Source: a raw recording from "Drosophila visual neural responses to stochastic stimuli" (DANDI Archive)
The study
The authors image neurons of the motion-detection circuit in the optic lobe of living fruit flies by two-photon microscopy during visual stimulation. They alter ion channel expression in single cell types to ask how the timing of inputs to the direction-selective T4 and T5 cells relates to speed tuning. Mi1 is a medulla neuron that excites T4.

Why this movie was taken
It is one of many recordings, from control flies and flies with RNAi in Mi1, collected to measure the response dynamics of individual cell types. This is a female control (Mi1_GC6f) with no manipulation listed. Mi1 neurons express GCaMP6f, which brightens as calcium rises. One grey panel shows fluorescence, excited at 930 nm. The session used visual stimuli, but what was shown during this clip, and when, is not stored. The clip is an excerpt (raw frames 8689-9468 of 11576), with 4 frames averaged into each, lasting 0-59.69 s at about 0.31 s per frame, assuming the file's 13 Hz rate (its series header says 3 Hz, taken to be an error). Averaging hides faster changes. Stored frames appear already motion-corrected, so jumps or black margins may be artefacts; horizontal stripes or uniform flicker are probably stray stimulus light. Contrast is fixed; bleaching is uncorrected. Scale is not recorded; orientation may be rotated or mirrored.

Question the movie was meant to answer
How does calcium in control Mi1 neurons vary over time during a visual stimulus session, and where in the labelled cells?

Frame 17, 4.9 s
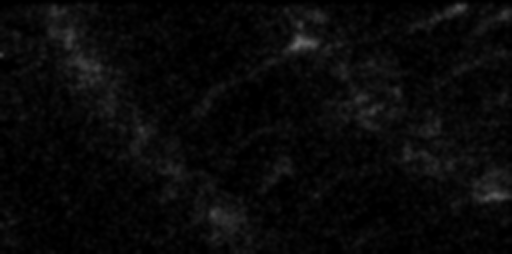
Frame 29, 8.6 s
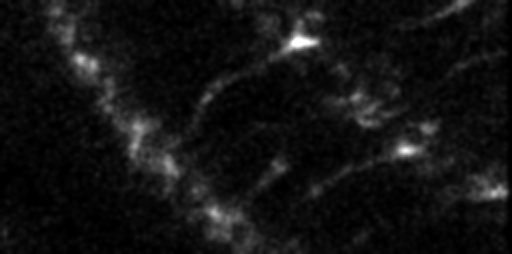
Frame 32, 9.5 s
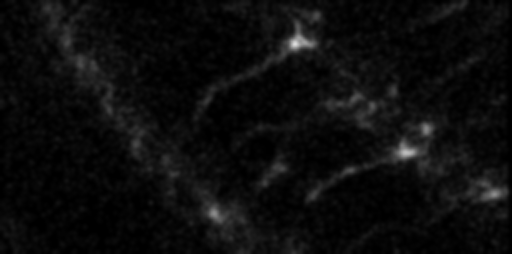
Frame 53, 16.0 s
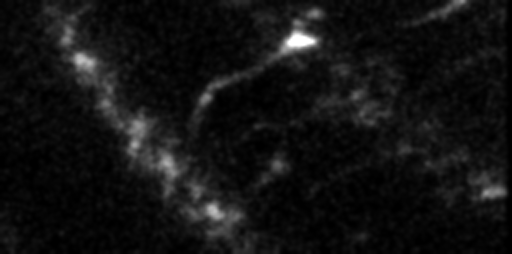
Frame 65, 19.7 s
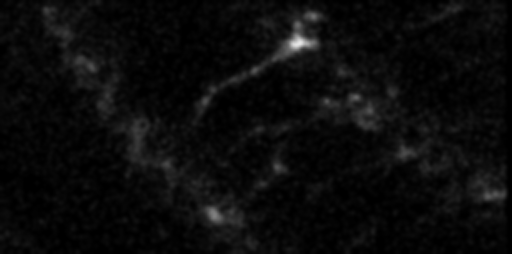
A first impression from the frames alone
A slow rhythm of roughly 9-10 s may underlie Mi1 calcium that the notes called irregular. Seen: raised episodes in the mid-band terminals and the first neuron centre near 7-9, 16-18.5, 25.5-27.7, 35.7-38.8, 45.2-48.6 and 55.4-58.5 s. They are separated by dim periods near 4.9, 11.7, 20.9-24.5, 33.8, 40.9-43.4, 49.5-52.6 and 59.7 s. The episode centres are about 9-10.5 s apart, with faster pulses riding on them. Inference: this is more regular than the summary says. A stimulus cycle near 10 s, an internal state or adaptation rhythm, or slow rocking of the brain through the focal plane could each produce it. GCaMP6f kinetics alone cannot, since they act over fractions of a second. Only six cycles are visible and I picked the peaks by eye, so chance is a real alternative. The absolute period also depends on the assumed 13 Hz rate.

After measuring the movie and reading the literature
Ten-second Mi1 rhythm is probably the visual stimulus
Calcium in some Mi1 neurons of one fly's visual system rises and falls about every 10 seconds; four of five other flies show the same period, and in three of those the stray screen light flickers on that cycle too, so the rhythm is probably the repeating visual stimulus, although this could not be shown directly in the first fly.

Mi1 is an ON cell of the fly medulla that drives the motion detector T4, so its calcium should reflect what the fly is shown. The first reader saw six slow episodes in one control fly and suspected a rhythm of 9-10 s.

What cannot be shown comes first. The stimulus log is missing, the source paper could not be opened, and the main movie's stray light has no significant cycle (p=0.10-0.19). Locking to the stimulus in this fly is therefore inferred.

The rhythm itself is in the pixels. All six episodes are there. Mid-band terminals peak at 0.100 Hz with autocorrelation 0.62 at 9.8 s, and one sinusoid explains 63% of their variance. Of nine labelled regions, four cycle strongly, one moderately and later, and four do not. Within this clip the case against chance is weak to moderate: searching all frequencies gives p=0.046 in the mid terminals, 0.17-0.28 in the other three strong regions, and 0.47 over all bright pixels. Small vertical shifts correlate with the cycle (r 0.4-0.5), but interleaved arbors that do not cycle argue against focus.

Repetition is the stronger evidence. With pixels not chosen for rhythm and the frequency band fixed from the main movie, four of five other flies show it (p=0.005 or less); one control does not (p=0.16). Three of these movies share raw frames. Their dark backgrounds flicker together at zero lag (r 0.48, 0.24, 0.72, larger than at every tested shift). Different brains can share that only through an external signal, most simply stray stimulus light. In three of three the flicker's strength cycles at 9.89 +/- 0.14 s, about threefold between alternate 5 s windows.

Whether Mi1 is phase-locked to those windows is less clear. Mi1 is higher inside them in two flies and higher between them in the para-RNAi fly; only the last beats phase-randomised surrogates (p=0.46, 0.38, 0.024). The argument thus rests on a shared period in five of six flies. I put stimulus locking in this movie at about 85%. What alternates (contrast, update rate or position) is unknown.

Four-frame averaging and a one-minute excerpt limit the test to six cycles; aliasing of a fast stimulus is unlikely given the near-square shape but not excluded. The 10 s value assumes 13 Hz.

Mi1 following a 5 s/5 s visual cycle is already in print (PMC13211874). The single para-RNAi fly's opposite phase is the only oddity, and receptive-field position could explain it. The observation is right but ordinary: probably stimulus structure, not a new neural rhythm.

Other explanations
1. Intrinsic or state rhythm, about 6%. For: 4 of 9 regions do not cycle, episodes vary in size, main-movie phase to stimulus unknown. Against: same period in 5 of 6 unrelated flies, and the period equals that of the stray flicker in 3.
2. Rocking through focus, about 4%. For: dy correlates 0.4-0.5 with the mid terminals in all crops; slow brain movement near 0.04 Hz is published (PMC7485980). Against: interleaved arbors do not cycle; n1 spatial concentration is only weakly tied to brightness (r 0.28); same period across flies. No structural channel exists to test it.
3. Chance from red noise, about 3%. For: six cycles, chosen after the fact, all-frequency p 0.047 at best and 0.47 unselected. Against: fixed-band repeat in 4 of 5 others.
4. Sampling artefact or stray light in the cells, about 2%. Four-frame averaging cannot create a slow rhythm from slow signals, but a fast periodic stimulus could alias; the near-square shape and shape-following pixel map argue against it, and mean background differs only about 1-10% between windows.
5. Absolute rate: the period is about 129-130 raw frames; 10 s holds only if 13 Hz is right.

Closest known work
PMC13211874 (nearest; opened by keyword): Mi1 GCaMP6f in flies shown 5 s ON / 5 s OFF full-field flashes, 10 s per epoch; Mi1 gives a transient then a sustained plateau at light onset. Same: Mi1 calcium following a 10 s stimulus cycle. Different: another laboratory; luminance steps, whereas here the variance of stray light alternates and its mean hardly changes. Left as new: nothing established.
PMC11450186 (opened by keyword): 5 s ON/OFF periodic flashes in fly visual neurons; same epoch length, no Mi1 rhythm in the passages.
PMC8371135 (opened by keyword): ternary noise stimuli, mainly Tm9; no 10 s alternation in the passages.
PMC7485980 (opened by keyword): slow periodic brain movement near 0.04 Hz in bath-application recordings, notch-filtered; bears on the focus rival, different frequency.
PMC5435463 (not opened): T4 input connectome, background only.

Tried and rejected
Stripe strength within background rows as a stimulus readout: it also rises with photon noise and gave mixed signs. The per-movie best periods and square fits of checks used pixels chosen for 0.1 Hz fit, so they are biased; the unselected test of a check replaces them as evidence of repetition. Matching the main movie's stray light to the others to find repeated noise: no convincing match. Predicting its stimulus phase: period error too large. Weak raw-background cycle in control rec_15983358 (p=0.028) is absent after regression (p=0.33), and the reverse in rec_15982393 (0.61 raw, 0.0004 regressed), so neither is counted. A travelling wave across columns: no consistent pattern across flies. Fast Mi1-to-flicker lag: not interpretable after averaging.

